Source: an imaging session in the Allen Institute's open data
# A mouse that sat still: visual cortex holds a motionless pattern, then signals its negative

This mouse was meant to run. For 26 minutes its wheel controlled the movement of stripes on a screen, so that brief interruptions could reveal how cortex reacts when vision contradicts action. It ran for less than 2% of that time. The stripes stood almost still, and the session became an experiment on staring.

An unchanging picture might be expected to drop out of cortical activity within seconds. Here nearly a third of the neurons imaged in primary visual cortex went on reporting where the stripes lay on the retina. When the stripes were briefly removed, those neurons usually reported the opposite pattern, as if dark and light had changed places. A neighbouring visual area had few such cells, but more that signalled the disappearance itself.

## The circuit and the experiment

Primary visual cortex (V1) receives the retinal image through the thalamus. Its classical "simple" cells have separate zones that prefer light and dark, so their firing depends on exactly where a stripe falls. "Complex" cells respond to a stripe wherever it falls within their field. The lateromedial area (LM) lies next to V1 and is one of its main targets.

The mouse was a five-month-old female, head-fixed, with no task or reward. Excitatory and inhibitory neurons alike carried the fast calcium indicator jGCaMP8s, concentrated in their cell bodies. Two-photon imaging followed 1,117 neurons in V1 and 907 in LM for 72 minutes, at about 9.5 frames per second. Each area was sampled at four depths, from about 60 to 400 µm. Activity is given as the percentage rise in fluorescence over baseline (ΔF/F).

The wheel-coupled stimulus was a vertical grating that repeated every 25° of visual angle. It was interrupted 140 times for 0.35 s, by a halt, a grey screen, or a drifting grating turned by 45° or 90°. The mouse also saw flashed gratings, a prerecorded run of moving stripes with the same interruptions, a zebra-patterned noise movie played twice, and small patches that mapped receptive fields.

The ordinary responses were in place. Information about a grating's direction appeared within 0.1 s of its onset, 60% of cells distinguished among directions, and 52% had a mappable receptive field. Both areas looked at much the same part of the screen. All measurements below come from this one session.

## 1. V1 keeps reporting where a still pattern lies

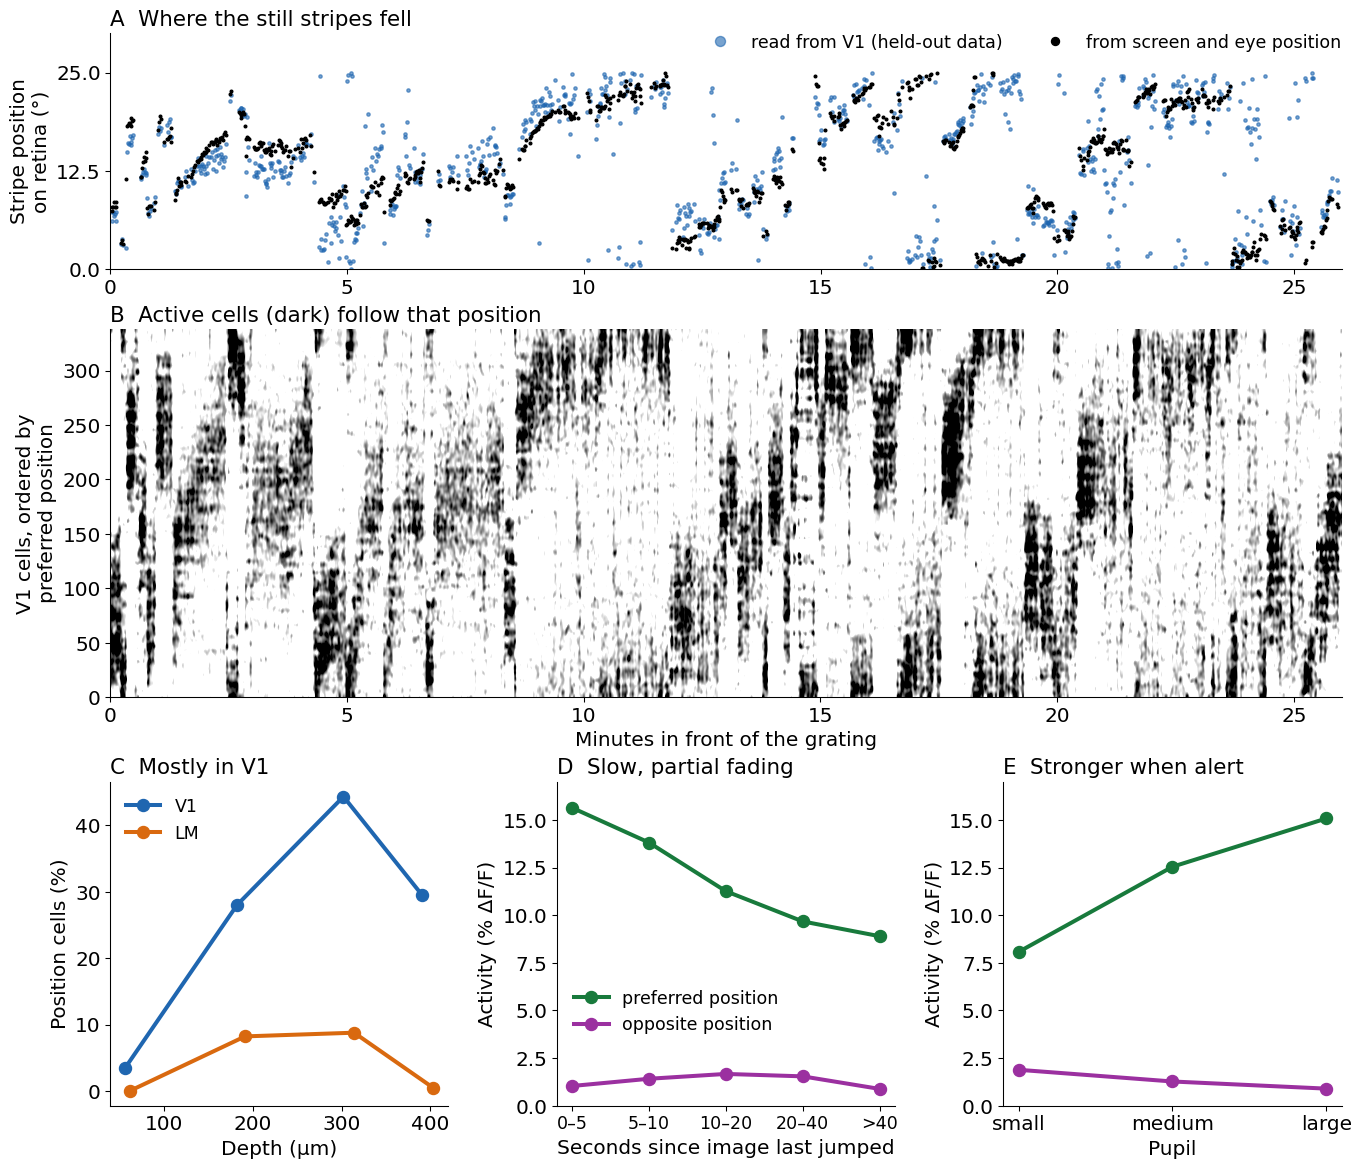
The stripes moved at less than 1° per second for 96% of the coupled period. Now and then a shuffle of the feet shifted them, or the eye moved. Each shift handed activity from one group of V1 cells to another, and the new group often stayed active for tens of seconds (panels A and B). Position on the retina here combines the screen with the tracked eye, whose uncalibrated movements were scaled to fit V1's activity.

In 338 V1 cells, or 30%, the position of the stripes on the retina predicted at least 5% of the variance in held-out activity, beyond what pupil size, movement, gaze and elapsed time could explain. I will call them position cells. Chance would have given 0.3%. Screen position alone identified only 2% of V1 cells and eye position alone 3%, so these cells follow the combination, which is the retinal image. One second of V1 activity located the stripes with a median error of 2.0°, against about 6° by chance.

The signal faded slowly and only in part (panel D). Cells at their preferred position averaged 16% ΔF/F in the first five seconds after the image jumped, and 9% when more than 40 seconds had passed. At the opposite position they stayed near 1%. Alertness mattered about as much: the preferred response was 8% when the pupil was small and 15% when it was large (panel E), although a wider pupil also admits more light. Jumps tended to come with a widened pupil, but each effect kept most of its size when the other was held constant.

The preferences belonged to individual cells. The surrounding mesh of axons and dendrites carried only about a tenth as much position signal, and neighbours less than 25 µm apart were barely more alike than distant cells. Half an hour later, when the prerecorded stripes drifted past at about two cycles per second, the same cells fired in the order their preferences predicted, with a delay of about 0.1 s.

These are probably simple cells fed by sustained light and dark signals from the thalamus. The eye drifted and the interruptions recurred, so the image was never perfectly stabilised, and both may have helped to keep the signal alive.

## 2. Position cells are concentrated in the middle depths of V1

Position cells made up 4% of V1 neurons at 56 µm, 28% at 182 µm, 44% at 302 µm and 29% at 391 µm (panel C above). Their peak lies near the expected depth of layer 4, where thalamic input arrives. In LM they made up 5.5% overall and no more than 9% at any depth.

LM was not simply less responsive. A flashed, stationary vertical grating excited about 10% of cells in each area. Among those cells, 62% in V1 were position cells, against 16% in LM. The gap also held among the cells with the cleanest signals, at 41% against 9%.

This fits the classical idea that later stages pool cells with different preferred positions, keeping the pattern and discarding its exact placement. Faster adaptation in LM could contribute too. The loss is incomplete, since LM as a population still located the stripes to within 2.4°.

## 3. Removing the stripes reveals their negative

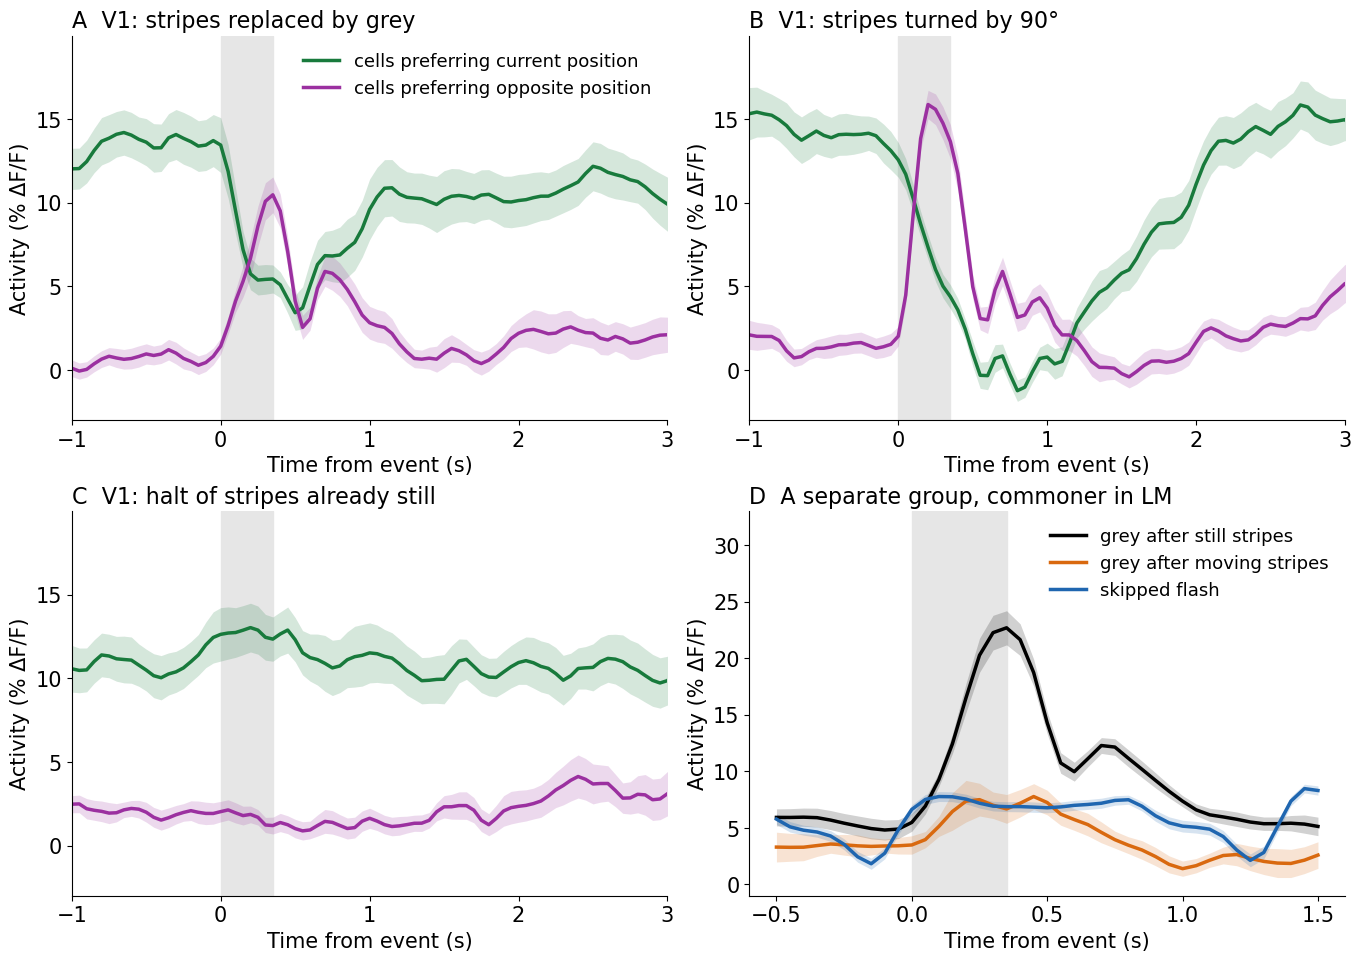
When the screen went grey, the V1 cells that had been signalling the stripes fell from 13% to 5% ΔF/F. Cells preferring the opposite position, with dark and light exchanged, rose from about 1% to 9% (panel A; grey bars mark the interruption and coloured bands the standard error). The two groups crossed within 0.2 s. Facing a blank screen, V1 briefly described a fainter grating displaced by nearly half a cycle.

The reversal was stronger when a turned grating replaced the vertical one (panel B). Among interruptions that followed a steady image, it occurred on all 31 turns of 90°, 23 of 26 turns of 45°, and 18 of 27 blanks. It occurred on only 1 of 29 halts, which left the screen unchanged (panel C). Which cells fired depended on where the old stripes had been, so a fixed liking for the new grating cannot explain it. The eye barely moved, and the pupil did not widen.

Recovery was slower than reversal. Once the original stripes returned, the position signal needed about 0.65 s to regain half its strength after a blank, and about 1.3 s after a turn. A third of a second of a different pattern thus disrupted the representation for roughly four times as long.

The reversal has the form of a negative afterimage. In other work, retinal ganglion cells rebound when a prolonged stimulus ends, providing a source for colour afterimages (Zaidi and colleagues, 2012). A similar rebound, relayed to simple cells, is the likeliest cause here. Release from opposing inhibition within cortex could add to it. A stationary flash lasting a third of a second left no such reversal, so it probably takes time to build. Beyond a few seconds, however, longer stares did not consistently deepen it, and an ordinary response to the local step in brightness may contribute. Whether the mouse saw an afterimage is unknown.

## 4. Another group, commoner in LM, signals the disappearance

The blank reliably excited 231 cells: 16% of those in LM and 7.5% of those in V1. They were rarest, at 3 to 4%, at the V1 depth where position cells were most common. Only 24 of them were position cells, though chance would have given only about 30. The two kinds of signal also shade into each other: in about a third of these cells, the response depended on where the stripes had been.

These cells were particular about what came before the grey (panel D above). When the long-standing stripes vanished, they rose from 5% to 19% ΔF/F, measured on trials not used to pick them. They reached only 7 to 8% on the eight occasions when grey interrupted moving stripes, when an expected flash was skipped, or when a brief stationary flash ended. Turning the stripes by 90° gave half the rise that the blank did. Their response did not wane over 35 blanks and was unrelated to pupil size.

They therefore do not just prefer a grey screen, nor do they respond to every surprise. One guess is that they pool V1's afterimage across positions, some of them unevenly. Against that, only 20% of them were excited by real vertical gratings, compared with 14% of other cells. They might prefer faint patterns, which were never shown, or rebound from inhibition that builds up during a long, steady view.

## 5. The other "mismatch" responses are largely visual

Only 3 of the 140 interruptions came while the mouse was running, so this session cannot test for a signal of violated motor predictions. Halting stripes that were already still excited 0.3% of cells, no more than chance.

Halts in the prerecorded motion did change the image, and the response depended on where the stripes stopped. Position cells that preferred that position gained about 12 percentage points of ΔF/F, while those preferring the opposite one lost 5 to 6. The difference had the same sign on all eight halts. A cell can thus appear to detect a halt because its favourite image has come to rest on it. Muzzu and Saleem (2021) likewise found that visual tuning, in their case a preference for slow motion, can account for responses to sudden stops of visual flow.

The turned gratings evoked response patterns that correlated at about 0.7 with those to ordinary flashes of the same gratings. They excited most of the cells that the flashes did, and at least as many others besides. In cells excited by the flashes, the 90° turn gave responses 1.4 to 1.8 times as large, depending on the baseline used. It did much the same during prerecorded motion that the wheel did not control. The 45° turn gained less, and by some measures hardly at all. Rare orientations probably gain by meeting rested cells and synapses, although a signal for visual novelty cannot be excluded.

## 6. Flashes of moving gratings quieten most cells, and their ending quietens them further

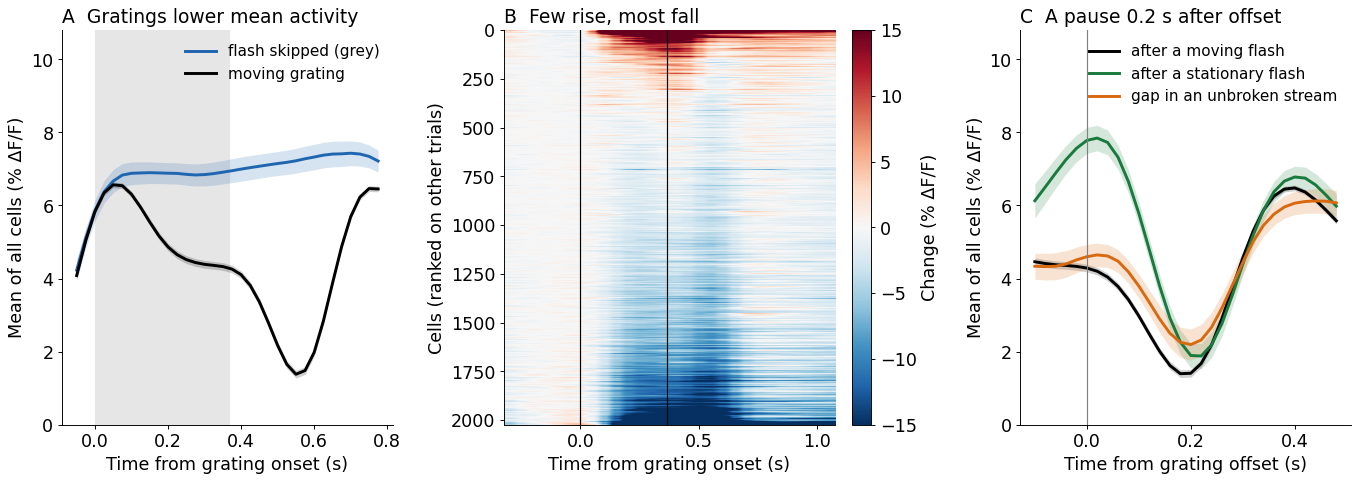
A full-screen moving grating lowered the average activity of this cortex. The mean was 4.4% ΔF/F during a flash and 6.9% when the flash was skipped (panel A). A repeatedly flashed vertical grating excited 14% of cells and suppressed 61% (panel B), or 43% if the glow of surrounding tissue is subtracted in full. Motion mattered, since a stationary flash left the mean at 6.6%.

Small patches over the receptive fields, in contrast, raised the mean by about 2 points. This suggests surround suppression, in which large stimuli recruit inhibition, although the patches also had finer stripes. Somatostatin interneurons are thought to supply part of that inhibition (Adesnik and colleagues, 2012; Dipoppa and colleagues, 2018).

When the grating ended, activity fell again, to 1.4%. The trough came 0.17 to 0.22 s after offset at every depth in both areas, and activity was back near the grey-screen level by 0.4 s. This pause followed 95% of 952 flashes. It also followed stationary flashes, and gaps in an otherwise unbroken stream of brief gratings, which ties it to the ending (panel C). It was present in the uncorrected fluorescence and came too late to be stray light from the screen. When the mouse was moving, it shrank to about 40% of its resting depth.

The pause seems to need a brief stimulus. When the long-standing stripes vanished, average activity rose, and the pause came only after they returned. Nor was there a clear pause when grey cut into the prolonged prerecorded motion.

Mouse visual cortex is known to produce visually evoked 3 to 5 Hz oscillations that reduce its responsiveness (Einstein and colleagues, 2017), and such rhythms involve the loop with the thalamus (Nestvogel and McCormick, 2022). My guess is that the pause is the silent phase of one such cycle. The imaging was too slow to establish that.

## 7. Shared activity has a global part, a depth-dependent part and a visual part

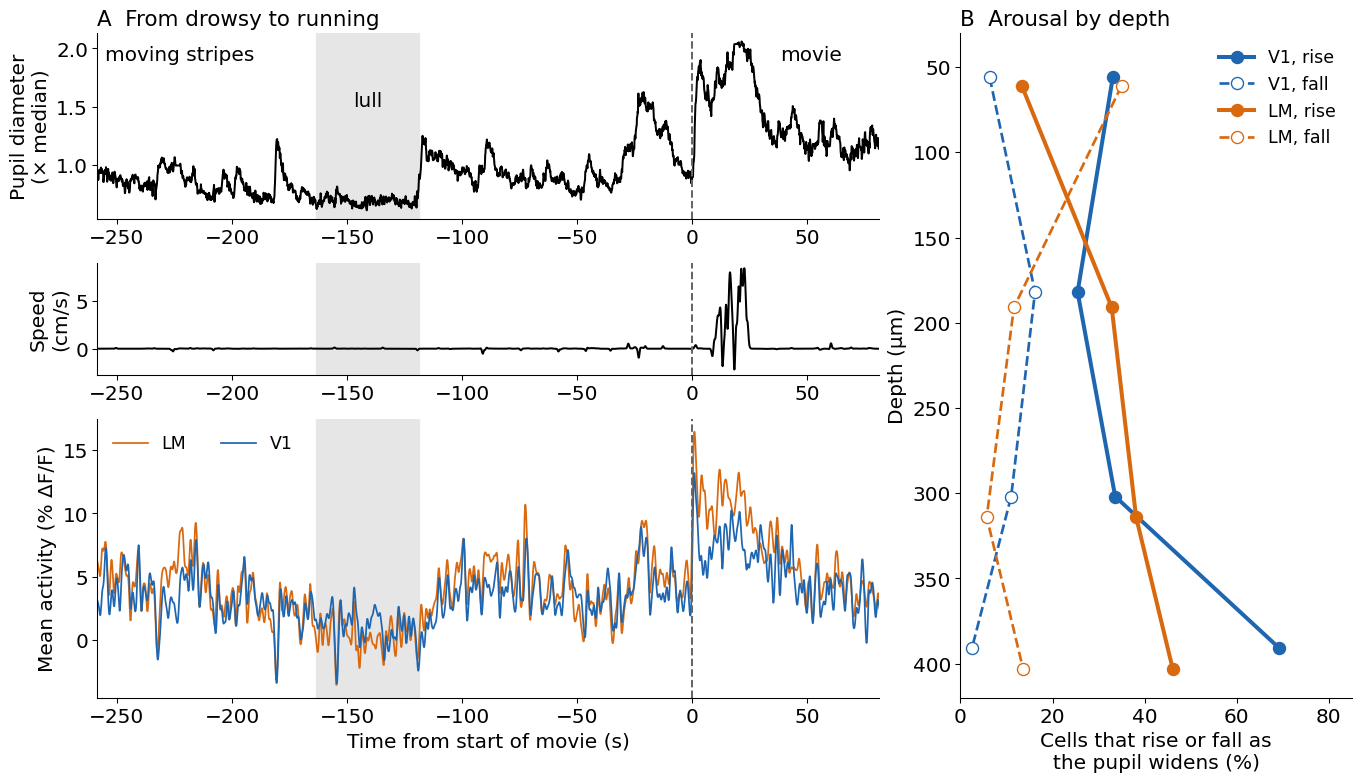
While the stripes stood still, V1 and LM waxed and waned together, often in swells about three seconds apart. Their mean activities correlated at 0.80, and still at 0.76 after allowing for pupil, eyelid and wheel movement. Nearly every cell, 97%, tended to rise with the other area's mean. Common thalamic or neuromodulatory input could produce this, though changes in blood flow may contribute to the signal.

Arousal acted unevenly across depth (panel B). With the mouse at rest, 69% of the deepest V1 cells became more active as the pupil widened, against 25 to 34% at the three depths above. The deep tissue around them brightened too, but about half of the cells still rose once its glow was fully subtracted. The shallowest LM cells leaned the other way, with 35% falling and 13% rising. The shallowest V1 cells did not share this reversal, so it may be local to that patch of LM.

During one 45-second lull in alertness, while the prerecorded stripes kept moving, the pupil shrank to 69% of its usual diameter and mean activity fell from 3.6% to 0.7% (panel A). Yet the position cells followed the moving stripes as strongly as at other times. Since a small pupil went with a weaker response to still stripes, holding a static image may depend more on alertness than following a moving one does. That suggestion rests on a single episode.

The switch to the movie, two minutes later, roused the animal. Mean activity jumped from 3.7% to 14% within two seconds, the pupil nearly doubled in diameter, and running began after 9.5 s. The movie's seamless restart produced almost no change, so the jump probably reflected the new kind of stimulus and the arousal it caused.

The visual part of shared activity could easily be mistaken for internal dynamics. Position cells with like preferences correlated at +0.24 and those with opposite preferences at −0.11, resembling rival assemblies that take turns. During receptive-field mapping the same pairs correlated at only 0.05 and 0.02. The rivalry came mainly from the image on the retina.

## 8. Very few cells respond to nothing

Only 25% of cells were clearly excited by any direction of flashed grating. Yet 89% repeated their pattern of activity across the two showings of the movie, including 87% of the cells that gratings failed to excite. Across all stimuli, about 4% of cells were either unresponsive or only suppressed, and just 1 to 2% showed no detectable response at all.

That 4% was unevenly spread. It made up 16% of cells at about 60 µm, 1.4% between 180 and 315 µm, and about 5% near 400 µm. Some of the shallow ones may be layer 1 interneurons driven mainly by signals from outside the visual pathway. These quiet cells were also dimmer and noisier than the rest, so some probably had responses too small to see. Ten minutes of movie is a more searching test than brief flashes, and it shows that most cells which full-screen gratings failed to excite were nonetheless following the screen.

